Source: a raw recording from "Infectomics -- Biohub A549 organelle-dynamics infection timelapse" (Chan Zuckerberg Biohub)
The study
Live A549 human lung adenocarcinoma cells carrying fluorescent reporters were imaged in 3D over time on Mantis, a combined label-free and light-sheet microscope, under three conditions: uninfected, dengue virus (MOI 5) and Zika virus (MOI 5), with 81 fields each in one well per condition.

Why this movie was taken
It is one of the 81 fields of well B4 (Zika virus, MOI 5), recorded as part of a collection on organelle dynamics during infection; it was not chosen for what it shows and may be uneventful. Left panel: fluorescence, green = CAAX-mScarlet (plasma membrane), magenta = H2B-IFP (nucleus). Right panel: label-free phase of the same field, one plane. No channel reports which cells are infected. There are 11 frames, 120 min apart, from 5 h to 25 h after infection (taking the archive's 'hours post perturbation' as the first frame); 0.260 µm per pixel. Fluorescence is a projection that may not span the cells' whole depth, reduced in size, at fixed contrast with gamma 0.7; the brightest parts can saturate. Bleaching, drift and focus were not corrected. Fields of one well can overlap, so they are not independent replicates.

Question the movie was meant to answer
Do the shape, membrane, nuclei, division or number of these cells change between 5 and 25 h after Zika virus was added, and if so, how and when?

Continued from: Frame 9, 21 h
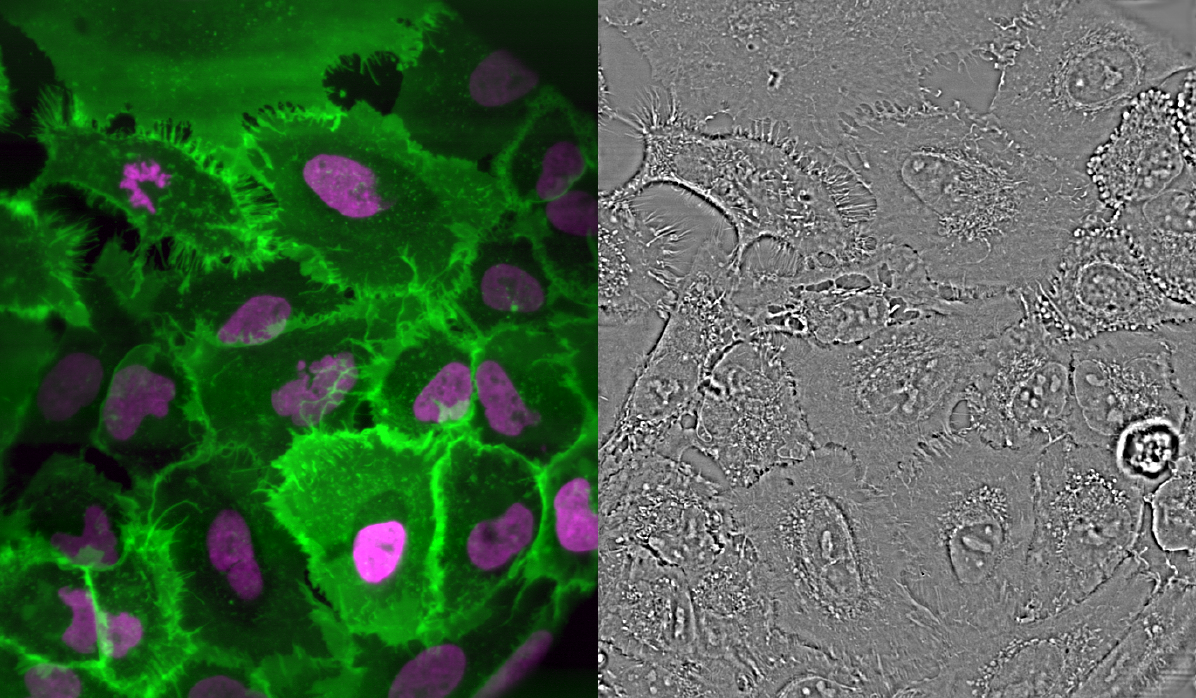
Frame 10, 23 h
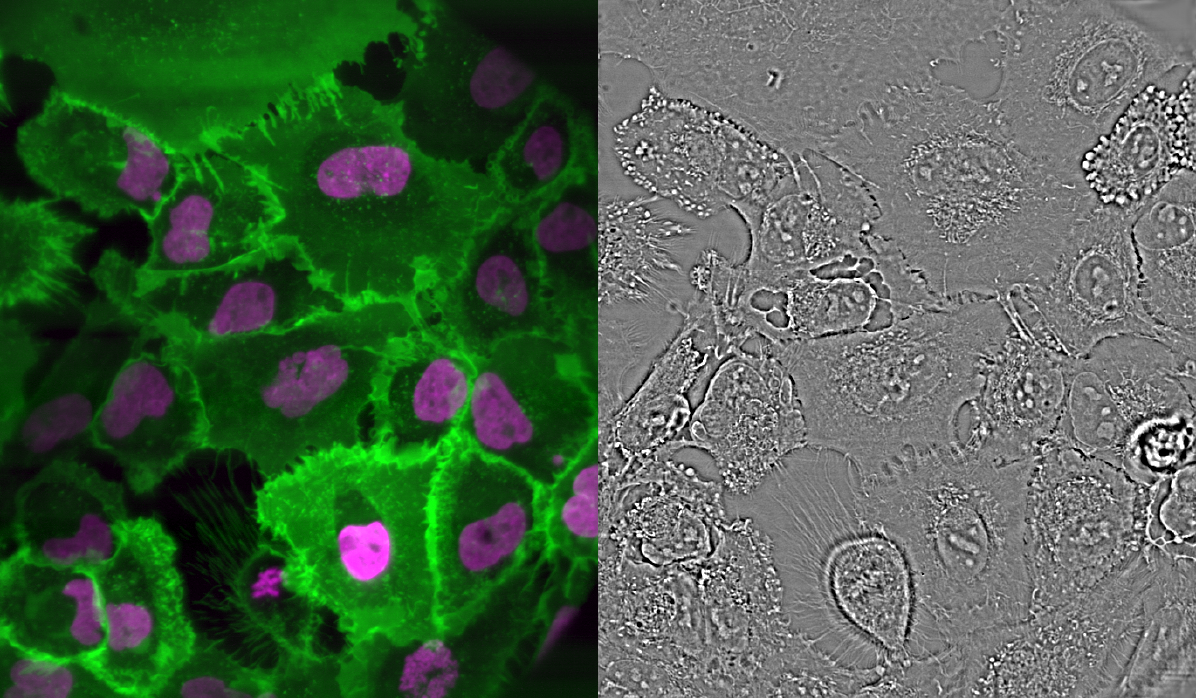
The upper-left cell has completed division: its prometaphase ring has been replaced by two daughter nuclei separated by CAAX-marked membrane, with nucleoli returning, so chromosome segregation, cytokinesis and much nuclear reassembly took under two hours. Both nuclei are notched, as the mother's was.

A second cell, beside the strongly labelled one, has entered mitosis. Its elongated nucleus has condensed into a small, jagged chromosome cluster, and the cell has rounded into a refractile teardrop, leaving long retraction fibres across about 400 µm² of bare substrate. This fits prometaphase or metaphase better than death. A nucleus at the bottom margin has turned coarse and mottled, possibly prophase.

The clear pockets around the elongated cell have grown and rounded, the longest reaching about 17 µm, and now line its nucleus on three sides. That growth over two hours suits swelling vacuoles or fluid trapped between overlapping cells, and the cell stays attached with intact nucleoli. The central nucleus keeps its clefts although the overlying strands have gone, so the strands are not required for them.

The beaded cell near the upper right has contracted, with larger refractile globules; blebbing, vacuolation or lipid droplets could explain this. A neighbour's beaded edge has smoothed, so beading can reverse. Division continues beside these possible vacuolar changes, none of which identifies infected cells.

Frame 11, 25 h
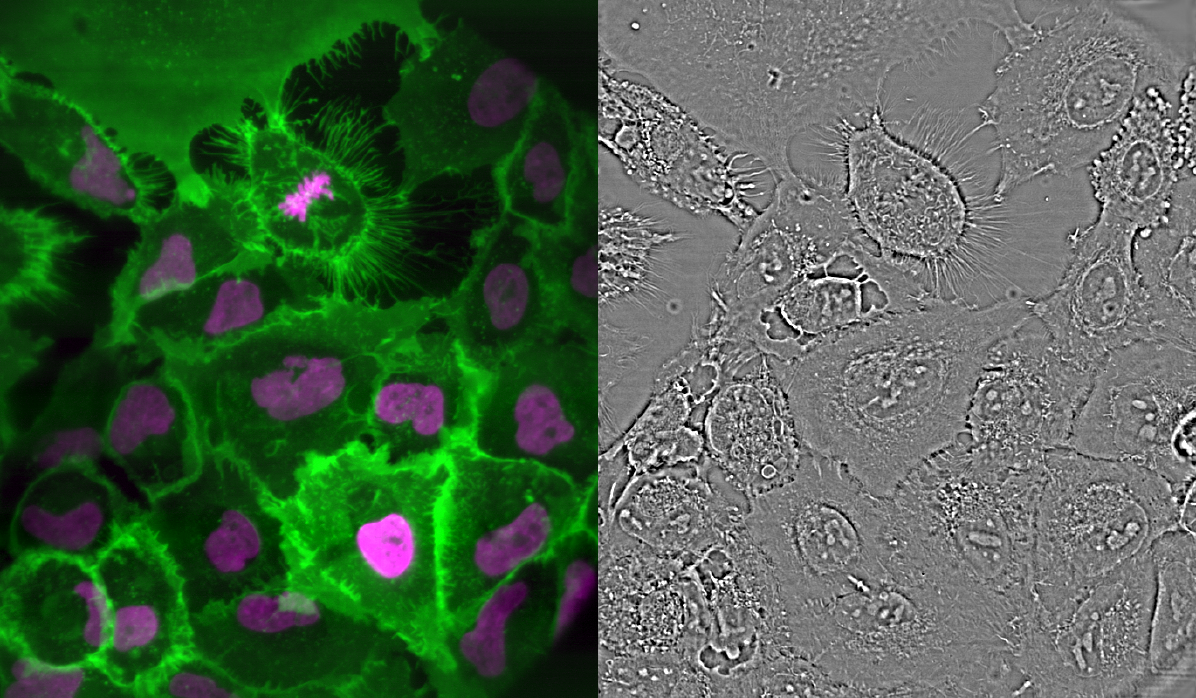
A third cell has been caught in mitosis: the broad upper-central cell, spread with a bilobed interphase nucleus at 23 h, has condensed its chromosomes into a ragged bar, consistent with late prometaphase or metaphase. Its cortex has pulled inward, leaving dense retraction fibres across newly bare substrate. CAAX-poor zones beside the plate probably mark a spindle excluding endomembranes.

The teardrop cell has apparently finished dividing. Two spread cells with nucleoli occupy its place, and its bare surroundings are covered, supporting mitosis over death. The mottled nucleus at the bottom margin is no longer identifiable, so prophase remains unconfirmed.

The first daughters' nuclei have separated at last, from about 1 to 19 µm edge to edge, one notched again. The central nucleus stays cleft without overlying strands.

The clear pockets still flank the elongated cell's nucleus, and similar ones now outline cells at lower left, where two nuclei are bent into crescents. Vacuoles and perinuclear viral compartments could do this, as could gaps between crowded cells. The beaded upper-right cell has elongated, with smaller globules, making irreversible blebbing unlikely.

By 25 h, division and migration persist alongside one probable death. Pockets and concave nuclei are the changes most worth testing as Zika effects, but infection status is unknown.

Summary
These A549 cells behave as a motile, proliferating epithelial sheet. Cells stay attached to their neighbours while lamellae crawl over and between them, so gaps open and close throughout. Retraction fibres appear and disappear within one or two frames. From 7 h the very large cell, apparently with at least two nuclei, moved largely out of view. One cell divided between 7 and 9 h, and another probably did by 11 h. The first daughters re-formed nucleoli and spread by 11 h. Their nuclei turned by 17 h but stayed within about 1 µm of each other until 23 h, and were about 19 µm apart at 25 h.

Later, mitosis was caught directly. A prometaphase cell at 21 h was two daughters by 23 h, a teardrop cell mitotic at 23 h had apparently divided by 25 h, and a third cell was in late prometaphase or metaphase at 25 h. Mitotic cells drew in their edges and left fibres across bare substrate; daughters then re-spread. One cell probably died and was extruded near 19 h. Clear pockets appeared around one cell between 19 and 21 h, grew by 23 h and persisted. In A549 cells given Zika at MOI 1, virus output rose sharply from 16 h, with no visible death at 24 h [PMC8265652]; no channel shows infection here.

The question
Partly. Shape and membrane changed in every interval, mainly through migration and mitotic retraction. Division continued: two early events (9 and 11 h), then two apparently completed divisions and one mitosis in progress at 21–25 h. One probable death appeared at 19 h, without widespread rounding. Cells crossed the field edges, so counts do not measure growth. Nuclei changed shape repeatedly; some at lower left became bent from 13–17 h and were crescents by 25 h. Median nuclear solidity (area over convex outline) was 0.96 at 5 h and 0.94 at 25 h, a small shift that touching and mitotic nuclei could produce. A second Zika field fell from 0.95 to 0.89, a third did not fall, and three uninfected fields stayed at 0.95–0.98. Neither this nor the pockets can be assigned to Zika without infection markers.

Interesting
1. Several nuclei are crescent- or kidney-shaped at 25 h, notably at lower left, where a rounded granular cluster sits beside one nucleus from 17 h. In other work, Zika builds a large ER-derived compartment beside the nucleus [PMC13517270] and draws actin, tubulin and vimentin around it [PMC10766649]; such a body might indent the nucleus. Notched nuclei also occur in uninfected fields, so crowding, migration or recent division could do it. Confidence that concavity increased is low to moderate, that it is viral low. Score concavity blind across all three conditions, then stain for dsRNA, NS3 and lamin.

2. Smooth-edged clear pockets surround the elongated central cell at 21, 23 and 25 h, with similar ones at lower left at 25 h. CAAX signal over them matches cytoplasm and not bare substrate, so they are not open holes. They could be large vacuoles, as described in Zika-infected cells [PMC7508361], or spaces under overlapping neighbours. I saw no such clusters in three uninfected fields at 23–25 h, nor clearly in two other Zika fields. Confidence that they are viral is low. Full 3D CAAX stacks, an ER marker and a fluid dye would distinguish these.

3. The first daughters began strongly lobed, smoothed by 19 h, and one was notched again at 25 h. This suggests a compliant lamina and slow reshaping after an irregular division, probably independent of infection. The central nucleus, by contrast, stayed cleft from 17 h whether or not membrane strands lay over it. Confidence is moderate for reversibility in the daughters, low for cause. Image H2B at minute intervals with lamin and centromere markers.

